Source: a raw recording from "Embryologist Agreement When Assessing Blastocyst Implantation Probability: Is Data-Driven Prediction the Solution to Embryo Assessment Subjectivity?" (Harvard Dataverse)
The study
Recordings of single human IVF embryos were graded for implantation probability by embryologists and by a model, to ask how well assessors agree. There are no treatment or control groups.

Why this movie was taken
It is one recording of many, collected as material for grading and not chosen for any particular event, so it may be uneventful. Its grade and outcome are not given. It shows one living embryo in a round culture microwell of a time-lapse incubator (EmbryoScope-type, inferred); the large ring is the wall of the well. Grey is label-free transmitted light at one focal plane; there are no fluorescent markers. No stimulus or treatment is recorded; insemination method and culture conditions are unknown. 476 frames, about 15.0 min apart (slightly uneven), run from 0.5 h to 119.5 h on the instrument's clock; frame 100 = 25.4 h, 200 = 50.4 h, 300 = 75.5 h, 400 = 100.5 h. Clock zero is inferred to be insemination. Pixel size is unknown. Later frames with no embryo in view were cut. The compressed source was shrunk from 500 to 360 px, corner labels were blanked, and there is no registration; abrupt whole-field changes in position, focus or brightness are probably from the instrument or dish handling.

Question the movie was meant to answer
What visible changes does this embryo undergo over the recording, and when, as a basis for judging its implantation probability?

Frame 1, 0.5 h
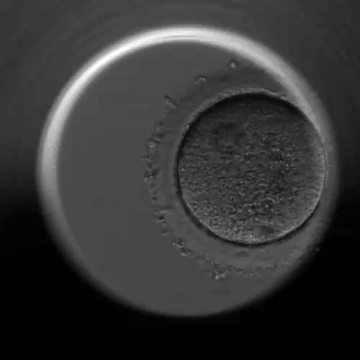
The movie follows one human egg at the start of development, seemingly newly inseminated. The single large cell carries the maternal mRNAs, proteins and mitochondria that should support its first divisions. Around it lies the zona pellucida, a clear glycoprotein coat that sperm normally bind and cross, and which later holds the blastomeres together. Ragged material on the zona's outer face is probably remnants of corona/cumulus cells. Such a stripped egg this early suggests ICSI, though the method is not recorded.

Normally, sperm PLCζ sets off calcium oscillations that release the egg from metaphase II arrest. It extrudes a second polar body, forms two pronuclei, and cleaves at about a day. The embryonic genome takes over mainly around the 4–8-cell stage, before compaction and blastocyst formation on days 4–5. The recording probes whether and when this embryo passes these steps, as a guide to implantation potential.

At 0.5 h the cell is round and undivided, with granular cytoplasm and little perivitelline space. No pronuclei are visible, as expected this early, and I cannot identify a polar body, which may lie out of focus. Fertilization therefore cannot yet be confirmed from the image.

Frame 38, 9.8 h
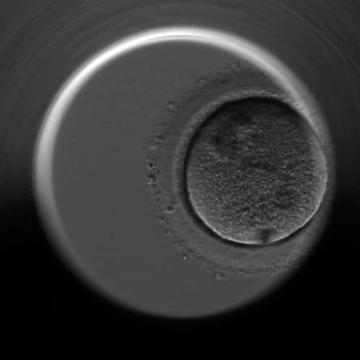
The egg has pulled back from its zona without dividing, a change consistent with activation. Its width falls by about 5%, gradually and mostly by 6.8 h, opening a perivitelline space on the side facing the well centre. In activated eggs, cortical granule release and actomyosin remodelling accompany such shrinkage, but recovery from handling or osmotic change could also cause it.

A ring-edged structure near the cortex is already faint at 0.5 h, clearer by 2.5 h and sharpest at 3.5 h. It then shows as adjoining rounded outlines and is still there at 9.8 h as a vague dark cluster. Pronuclei usually form several hours after sperm entry, so a structure present from the start is more likely a group of vacuoles or clustered smooth ER; its blurring is probably focus.

Near the opposite cortex, a small dark notch sharpens by 5.5 h and persists. It might be a polar body overlying the edge or a cortical indentation. Without two clear pronuclei or a definite second polar body, normal fertilization remains unproven.

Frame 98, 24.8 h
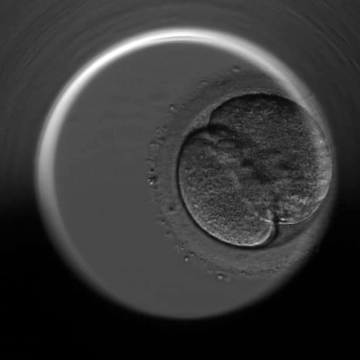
The zygote has finished its first cell cycle and is dividing in two. Near its centre a round, thin-edged body emerges from about 14 h and is sharp by 17 h, with small bright inclusions that are probably nucleoli; a fainter outline adjoins it until 21.8 h. These are probably the two pronuclei, brought together along microtubules while DNA replicates, though the second never sharpens enough to be certain.

The outlines fade within half an hour and are gone by 22.3 h, leaving even cytoplasm, as expected when the envelopes break down at entry into mitosis. The cell also draws in from its zona, losing about 5% of its height, so its cortex is probably tensing; in mouse zygotes, area changes at this stage depend on calcium and actin [PMC8713988]. At 24.3 h opposite sides flatten, and by 24.5 h opposing furrows, presumably cut by a contractile actomyosin ring, separate two blastomeres, the one nearer the well wall apparently larger. Folded membrane along their boundary at 24.8 h suggests cleavage is finishing; fragments there are possible.

The ringed structure near the cortex survives envelope breakdown, which fits a vacuole or smooth ER cluster and not a pronucleus. One furrow opens close to the cortical notch, fitting a polar body there without proving it.

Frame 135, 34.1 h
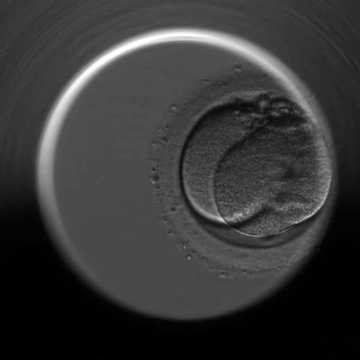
The embryo has finished its first cleavage and spends most of this interval as two interphase blastomeres, probably copying DNA for the next division. From 25.0 h a continuous membrane separates them. They then shift within the zona before settling into an overlapping arrangement by 29.6 h, as cells with little adhesion can. The lower edge of the inner blastomere shows through its neighbour, so the size difference I described at 24.8 h may be partly overlap.

By 27.3-27.8 h a cluster of small vesicles appears where the blastomeres meet the zona, and it persists. These are probably anucleate fragments shed by an unstable cortex during or after cytokinesis, although rotation could have brought existing ones, or a polar body, into view.

Faint round areas, probably nuclei, show in the inner blastomere at 27.3 h and in both by 28.8 h. By 33.3 h neither is visible and the cytoplasm looks even, as it did before the first cleavage, so the cells may have entered mitosis, though focus could blur nuclei. By 34.1 h the blastomere nearer the well wall has lost its smooth round outline, with a shallow indentation beside the fragments and a flattened opposite edge. Cortical tension is probably changing as division approaches, but no second cleavage furrow is evident.

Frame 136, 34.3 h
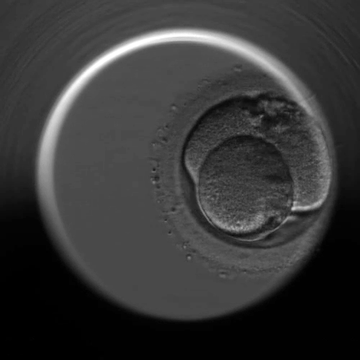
The embryo has probably begun its second round of cleavage, with one blastomere dividing ahead of its sister. Within one 15-minute step a sharply outlined round cell appears in the middle, about four-fifths as wide as the blastomere nearer the well wall had been. If both are near-spherical, that is roughly half the volume, as expected of a daughter, since cleavage splits cytoplasm without growth. Cytoplasm also lies beside it toward the well centre and against the well wall, where a new free lower edge has formed. Three cells fit this best.

I did not see the furrow, and the round cell and fragments hide any boundary behind it, so two rearranged blastomeres remain possible. The zona's surface debris has not moved, so the cells shifted inside it. The loss of roundness at 34.1 h now looks more like the start of division than a change preceding mitosis. The fragments remain in place. Asynchronous division is common in human embryos and gives a transient three-cell stage.

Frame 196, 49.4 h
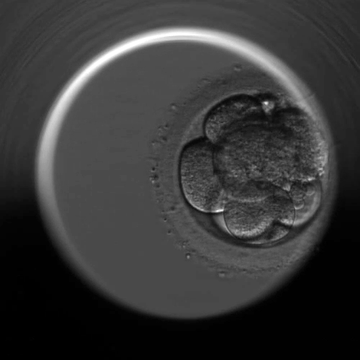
The embryo completes its second round of cleavage within about an hour, pauses, then enters the third. At 34.6 h two overlapping cells lie where the single round one was, and by 35.6 h four blastomeres are distinct at the top, toward the well centre, at the bottom and in the middle, so any three-cell stage was brief. This arrangement holds until 44.3 h with only slight shifts, consistent with a long interphase of DNA replication. A small round spot in the bottom cell at 44.3 h might be a nucleus.

From 44.6 h the embryo reorganises abruptly, about 10 h after the three-cell stage; in one series the comparable interval had medians of 11.7-13.3 h [PMC12477988]. By 46.8 h it consists of smaller, overlapping cells, a cleft frees the uppermost cell by 47.3 h, and the arrangement then holds to 49.4 h. I count at least six outlines; eight is possible, as overlap hides some. The embryo fills the same zona, as expected of cleavage without growth.

Fragments line the side near the well wall from 34.8 h, either shed during cytokinesis or moved there, and larger vesicles collect between the blastomeres beside them from 46.1 h. Human embryos activate their genome mainly around this stage, but these images cannot show that.

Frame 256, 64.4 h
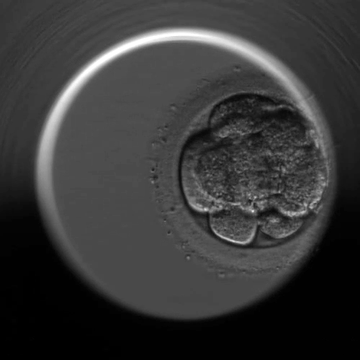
The embryo rests through another long interphase, then divides again, probably starting its fourth cleavage round. From 49.4 to 56.9 h the same blastomeres hold their places with small shifts, as expected while they copy DNA. By 59.4 h the bottom cells have changed shape and new boundaries cross the centre; by 61.9 h the embryo has reorganised into smaller, rounder cells, including a rounded uppermost cell and several lobes at the bottom. The roughly 12 h gap since the last burst fits a full cell cycle, though laggards finishing the third round could contribute. I count about eight or nine outlines, a minimum because cells overlap.

By 64.4 h two small cells, split by a cleft, sit at the bottom, while boundaries in the main mass are harder to follow. Blastomeres may be flattening against each other there, as E-cadherin adhesion later drives in compaction, but overlap and focus could also hide borders. The lobed outline argues against full compaction. Fragments near the well wall become less distinct after 59.4 h, perhaps displaced or covered by the dividing cells.

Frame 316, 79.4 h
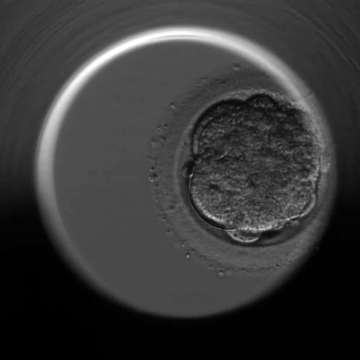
The embryo compacts into a morula, but loosens twice on the way. From 64.4 to 69.4 h the bottom cells are drawn into the main mass and most internal borders fade, leaving one distinct cell at the top, so the blurring at 64.4 h was probably early compaction. The outline becomes lobed around 71.9 h and smoother by 74.1 h. It then loosens more strongly: from 74.9 to 76.4 h rounded cells bulge, deep clefts open and internal borders reappear, before the mass smooths again by 77.2 h. Such decompaction and recompaction occurred at least once in about 60% of human morulae in one series [PMC9883889]. Blastomeres often loosen when they round up for mitosis, and 10-15 h since the last burst fits, but I cannot see individual divisions.

By 79.4 h the mass is about a tenth narrower than at 64.4 h and has pulled back from the zona. In human embryos, actomyosin tension at the outer cortex drives such tightening, with E-cadherin holding the cells together; it prepares outer cells to become trophectoderm. Scalloped, thin-edged bulges remain, so compaction may be incomplete. A clear rounded body is left outside at the bottom from about 74 h, and small bodies lie there and beside the inner edge at 79.4 h, probably fragments or excluded cells.

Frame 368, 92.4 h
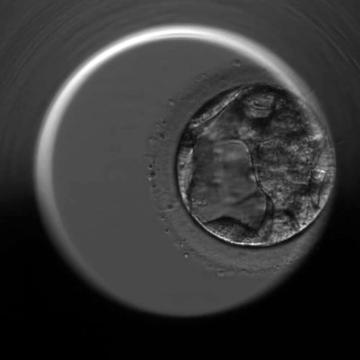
The morula becomes a blastocyst: its outer cells are now probably working as a sealed, pumping epithelium. Compaction is mostly smooth by 81.7 h, small clefts open on the side toward the well centre from 82.9 h, and by 85.9 h clear fluid pockets lie there, separated by thin boundaries. Small lumens may be merging, since by 90.2 h one larger cavity dominates; it spans roughly half the embryo's width by 92.4 h. In mammalian embryos, Na⁺/K⁺-ATPase draws in ions, water follows partly through aquaporins, and tight junctions hold the fluid in.

The embryo widens by about a fifth from 79.4 h and fills its zona. Shallow dents notch its outline at 89.7-89.9 h as one smooth compartment shrinks, then fill again, so the early epithelium may shift or leak a little fluid, but there is no full collapse. Cells around the cavity stretch thin against the zona, as expected of trophectoderm. The granular mass toward the well wall probably contains the inner cell mass, but overlapping trophectoderm hides its limits. The bodies outside at 79.4 h are no longer distinct, perhaps squeezed flat or reincorporated. If clock zero is insemination, this cavitation is early: blastulation began at about 100 h on average in one series [PMC12477988].

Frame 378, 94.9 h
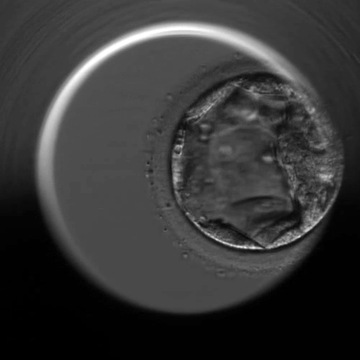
The blastocyst is expanding steadily, so its trophectoderm is probably sealed well enough for pumped-in fluid to build pressure. The embryo widens by about 8–10% in 2.5 h, roughly 30% more volume if it stays near-spherical, with no collapse. The cavity grows from under half to about 60% of its width and spreads along the upper and lower walls. The zona narrows between the enlarging embryo and the nearly stationary debris on its outer face, as expected when pressure stretches it.

Trophectoderm cells flatten as the cavity enlarges. Where two meet at the bottom, a bulging cell and its neighbour become thin wedges joined at a sharp corner, probably held by their junctions. The granular mass toward the well wall becomes narrower, more likely through outer cells spreading and inner cells being displaced than through cell loss; inner cell mass borders remain unclear. A small rounded body stays on its cavity face from 92.9 h, perhaps a bleb or fragment.

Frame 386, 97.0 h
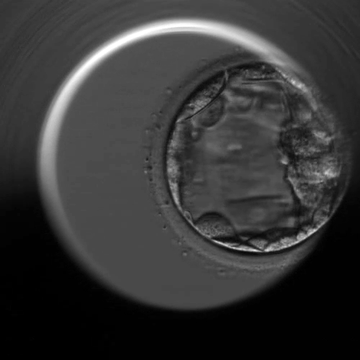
The blastocyst keeps expanding while some trophectoderm cells round up, probably for division, without the cavity losing fluid. The embryo grows by another 4–7% across and the zona thins further beside the debris, so the epithelium still holds pressure. At the bottom, the flattened wedge described at 94.9 h begins to lift at 96.0 h and is a smooth dome by 96.2 h, bulging into the cavity. A cell near the top does likewise by 96.7 h; at 97.0 h its inner face is flatter and a rounded body lies beside it. In other epithelia, mitotic cells round by stiffening their cortex and loosening basal attachments while keeping junctions. I see no cleavage furrow, so local contraction remains possible, and that body could be a daughter or a neighbour.

Near the well wall, the granular mass becomes better defined as its upper flank thins, perhaps because inner cells gather while overlying cells spread. The small bodies on its cavity face change, with a second prominent by 95.7 h and shrinking by 97.0 h, fitting transient blebs better than one fixed fragment.

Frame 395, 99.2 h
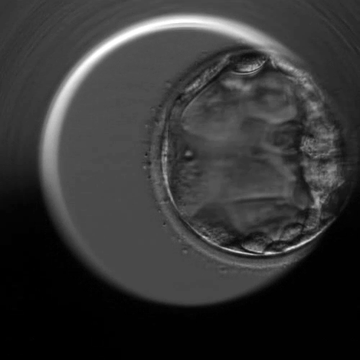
The blastocyst keeps inflating while the rounding described at 97.0 h proves temporary. Its height grows by roughly 8% and its width by about 5%, so the trophectoderm still holds fluid as individual cells change shape. The bottom dome, still raised at 97.2 h, has flattened by 97.7 h, while neighbours toward the well wall bulge. About 1-1.5 h of rounding would fit mitosis, but I see no furrow, so contraction and respreading remain possible.

Near the top, a cell with a straight inner edge at 98.2 h becomes two bulges separated by a cusp at 98.5 h. One persists as a lens while the other thins by 99.2 h; this may be cytokinesis, or neighbours rearranging.

From about 98.5 h a wedge-shaped cell projects into the cavity from the upper end of the granular mass, and by 99.2 h it is rounding up there. It could be preparing to divide or beginning to detach; the frames do not decide, nor show whether it belongs to the mass or to overlying trophectoderm. The mass itself becomes thinner and lies closer to the well wall, with a tapering strand toward the bottom cells. Spreading now explains it better than the gathering I suggested at 97.0 h. I see no breach in the zona.

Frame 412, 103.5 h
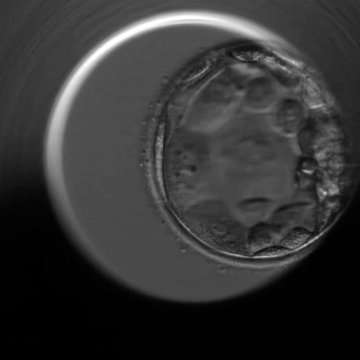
The blastocyst is adding trophectoderm cells while it inflates, and one cell now gives the clearest evidence of division so far. On the wall facing the well centre, a flat granular cell rises into a large dome from 100.2 h, is still single at 101.5 h, and by 101.7 h is replaced by two smaller rounded bodies side by side; both have flattened by 103.0-103.5 h. Rounding, splitting and respreading in about 3 h fits mitosis, although the furrow fell between frames. This makes mitosis more plausible for the domes at 97-99 h.

The embryo still widens by roughly 5% and its zona thins, so the junctions apparently stay sealed during division. Expansion per hour is slower than before.

The cell that was rounding beside the granular mass at 99.2 h becomes a complete, ring-edged sphere by 100.2 h and remains one at 103.5 h, longer than the dividing cell stayed rounded. It may be a cell detaching into the cavity, or a trophectoderm cell out of focus. A small refractile body on the mass from 103.2 h could be a bleb or dying cell. The inner cell mass remains hard to delimit.

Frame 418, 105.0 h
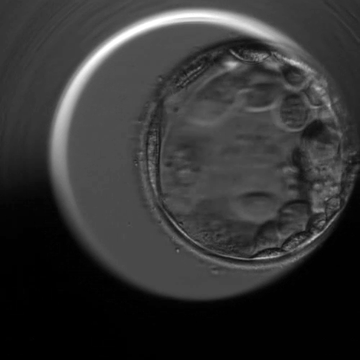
The blastocyst is still inflating gently, by a few per cent, while a short-lived bulge grows and vanishes on the granular mass. The small refractile body of 103.5 h enlarges into the cavity by 104.2 h, becomes a smooth, nearly clear dome by 104.5–104.7 h, and is gone at 105.0 h, leaving only faint shadows. Swelling for about an hour and disappearing within 15 minutes best fits a fluid-filled bleb, pushed out where membrane detaches from cortical actin, then retracted or shed. A dying cell drifting out of focus remains possible, since the embryo also shifts slightly in that last step.

Trophectoderm cells keep changing shape: one beside the mass at the bottom domes inward, and near the top a small round cell appears by 104.7 h and is clear by 105.0 h. These could be rounding for mitosis, but I see no furrow. The ring-edged cell has not changed for over 4 h, making mitotic rounding unlikely there. The cavity loses no fluid, so the epithelium stays sealed.

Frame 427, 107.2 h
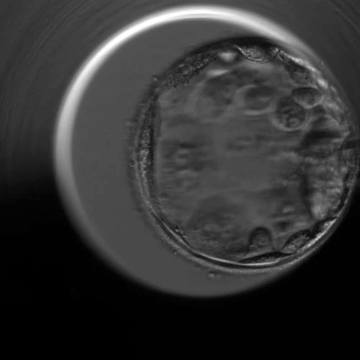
The blastocyst goes on inflating, by roughly 5% across, so its trophectoderm stays sealed while individual cells rapidly change shape. The small round cell noted near the top at 105.0 h loses its outline by 105.7 h and looks flattened by 106.2 h. The wedge-shaped cell beside it bulges inward by 105.7 h and remains a compact oval body at 107.2 h, partly overlapping the ring-edged cell. Rounding for mitosis is possible, but I see no furrow; tension from the spreading neighbour could also reshape it.

At the bottom, a broad cluster of domes subsides by 106.2 h, leaving one narrow dome and flatter cells toward the well wall. Respreading under cavity pressure probably explains this, with some loss of focus.

Another small bulge rises on the granular mass, is ring-like at 105.7 h and is gone by 106.2 h, supporting repeated blebbing. The ring-edged cell persists beyond 6 h, with coarser internal texture; vacuoles or early degeneration are possible. The zona shows no clear breach.

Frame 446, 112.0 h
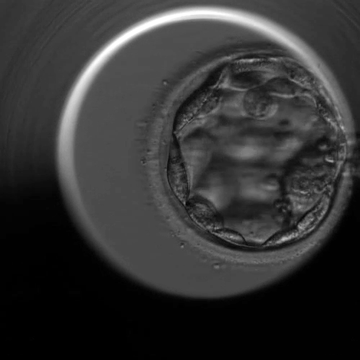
The blastocyst collapses, then begins to recover: its trophectoderm seal probably fails at least briefly after some 18 h of expansion. From 107.2 to 111.0 h the embryo barely grows. A smooth round body stands in the cavity beside the granular mass at 107.7 h and is gone by 108.0 h, perhaps another bleb. From 108.0 h the mass draws down the wall and thickens into the cavity, exposing pale rounded cells above it, so a contraction or rearrangement there starts about 3 h before the collapse.

Between 111.0 and 111.2 h the embryo loses about a quarter of its outline area, some 35-40% of its volume if near-spherical, and dents away from the zona toward the well centre. The mechanism of spontaneous collapse is unclear; failing junctions or ion pumping have been proposed [PMC10546075], and contraction may contribute, but I see no leak site. A clear body in the new gap may be a tether or bleb.

Released from stretch, trophectoderm cells shorten into thick lenses with cusps at their junctions. The zona recoils and thickens, showing elasticity and no obvious breach. By 112.0 h the dents have filled and the gap has mostly closed, suggesting resealing and renewed pumping, helped by zona recoil, though the width has not recovered. The ring-edged cell survives intact, shifted toward the well centre.

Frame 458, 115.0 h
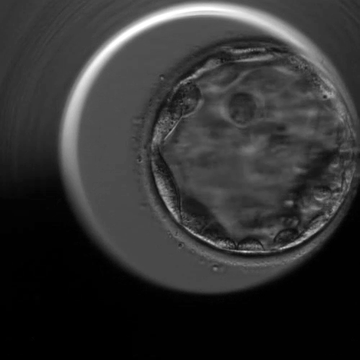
The blastocyst reinflates after its collapse, so the trophectoderm has resealed and its ion pumping again outpaces any leak. The embryo widens by about 15% and the remaining gap closes. Most of this happens by 113.5 h, with slower growth afterwards, perhaps because the stretching zona, which thins again, resists more as pressure builds. Recovery within hours shows the collapse did no lasting damage to the epithelium.

Trophectoderm on the side toward the well centre flattens first, but an upper cell there bulges from 114.0 h and is a large granular dome by 115.0 h. Two small domes appear at the bottom by 113.0–113.5 h and persist. Mitotic rounding is possible, but I see no furrow. The granular mass flattens back toward the well wall, supporting contraction as the cause of its earlier bulge.

The ring-edged cell shows coarse internal clumps at 112.5–114.0 h, then a dark core within a pale rim by 115.0 h. Its contents may be condensing as it degenerates, though focus could contribute. I see no zona breach.

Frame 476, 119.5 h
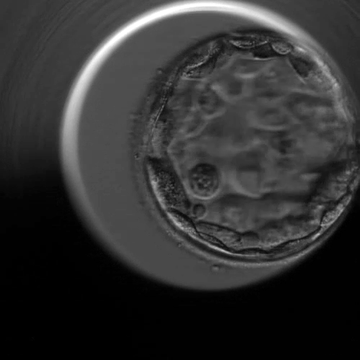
The blastocyst keeps inflating, by about 5% across and mostly by 117.2 h, so its trophectoderm still holds fluid after the collapse. The large upper dome of 115.0 h becomes two rounded bodies side by side by 115.5 h, with a crease between them, and both then lose definition against the wall. That sequence of rounding and splitting probably marks another trophectoderm division, though overlap with a neighbouring cell could mimic it. As the bottom wall stretches, the domes noted at 113.0-113.5 h sink from 116.5 h and become thin, overlapping wedges by 119.5 h. Near the top, several small thick cells appear by 119.5 h, from proliferation, local contraction or a shift in focus.

The ring-edged cell travels about a third of the embryo's width between 115.0 and 116.2 h, past wall cells that barely move, then stays beside the lower wall. It is therefore probably loose in the blastocoel, not an out-of-focus trophectoderm cell. Its clumped, granular contents suggest degeneration more than the simple condensation I proposed. A smaller ringed body lies near it from about 117.2 h, perhaps a fragment.

The granular mass spreads along the lower wall, still without clear inner cell mass borders. The recording ends with an expanded blastocyst inside a thinned zona, with no hatching visible.

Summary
This human embryo goes from one cell to an expanded blastocyst, first dividing the egg's cytoplasm without growth, then building an epithelium that inflates it. Probable pronuclei meet centrally and fade by 22.3 h, and the first furrows are present by 24.5 h. Second-round cleavage begins by 34.3 h and gives four cells by 35.6 h. Further bursts follow at about 44.6-47 h and 59-64 h, separated by quiet interphases. The blastomeres flatten together from about 64 h, loosen at about 72 h and more strongly at 74.9-76.4 h, and are mostly smooth by 81.7 h. Fluid pockets appear by 85.9 h and one cavity dominates by 90.2 h. In mammalian embryos, Na⁺/K⁺-ATPase pumping draws in water and tight junctions retain it. Trophectoderm cells stretch, round and probably divide as the zona thins. The blastocyst collapses between 111.0 and 111.2 h, largely refills by 113.5 h, and at 119.5 h is about 1.4 times the egg's original width, with no hatching visible.

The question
The movie answers this partly. It shows the main sequence and timing clearly: first cleavage (24.5 h), second cleavage (34.3-35.6 h), compaction with two loosenings (64-82 h), cavitation (85.9 h), expansion (92-111 h), and collapse with recovery (111.2-113.5 h). Reaching an expanded blastocyst early, and refilling after collapse, would generally favour a good grade. Fragments might count against it, and so might the collapse: in pooled studies, collapse goes with fewer euploid embryos and ongoing pregnancies, though live birth rates did not differ significantly [PMC10546075]. Several grading criteria remain unclear. Two pronuclei were only probable (about 14-21.8 h), later cell counts are minimums, and the inner cell mass never had distinct borders. Times assume clock zero is insemination. Without a grade or outcome, implantation probability cannot be judged from this embryo alone.

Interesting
1. A cell projecting from the upper end of the granular mass at about 98.5 h rounds into a sphere by 100.2 h, later drifts through the blastocoel, and is coarse and clumped at 119.5 h, with a smaller ringed body nearby. It could be a cell eliminated because of damage or aneuploidy. That it ends up loose is fairly likely; its source and cause are guesses. Caspase or viability dyes, and sequencing it against the embryo, would test this.

2. The collapse took no more than one 15-minute step after about 18 h of expansion, and reversed quickly. The granular mass had already begun to bunch about 3 h earlier, which makes contraction worth considering. Junction leakage, active contraction, or both could explain it; the shrinkage is certain, the mechanism is not. Fluorescent dextran with live actin and junction imaging, plus myosin inhibition, in donated research embryos would separate them.

3. A wall cell domed from 100.2 h was replaced by two bodies by 101.7 h without deflation, and a second dome did the same at 115.5 h, suggesting that trophectoderm divides while sealed. I am moderately sure for the first, since the furrow was missed, and less so for the second. Live DNA and junction labels at minute intervals, with dextran, would test it.

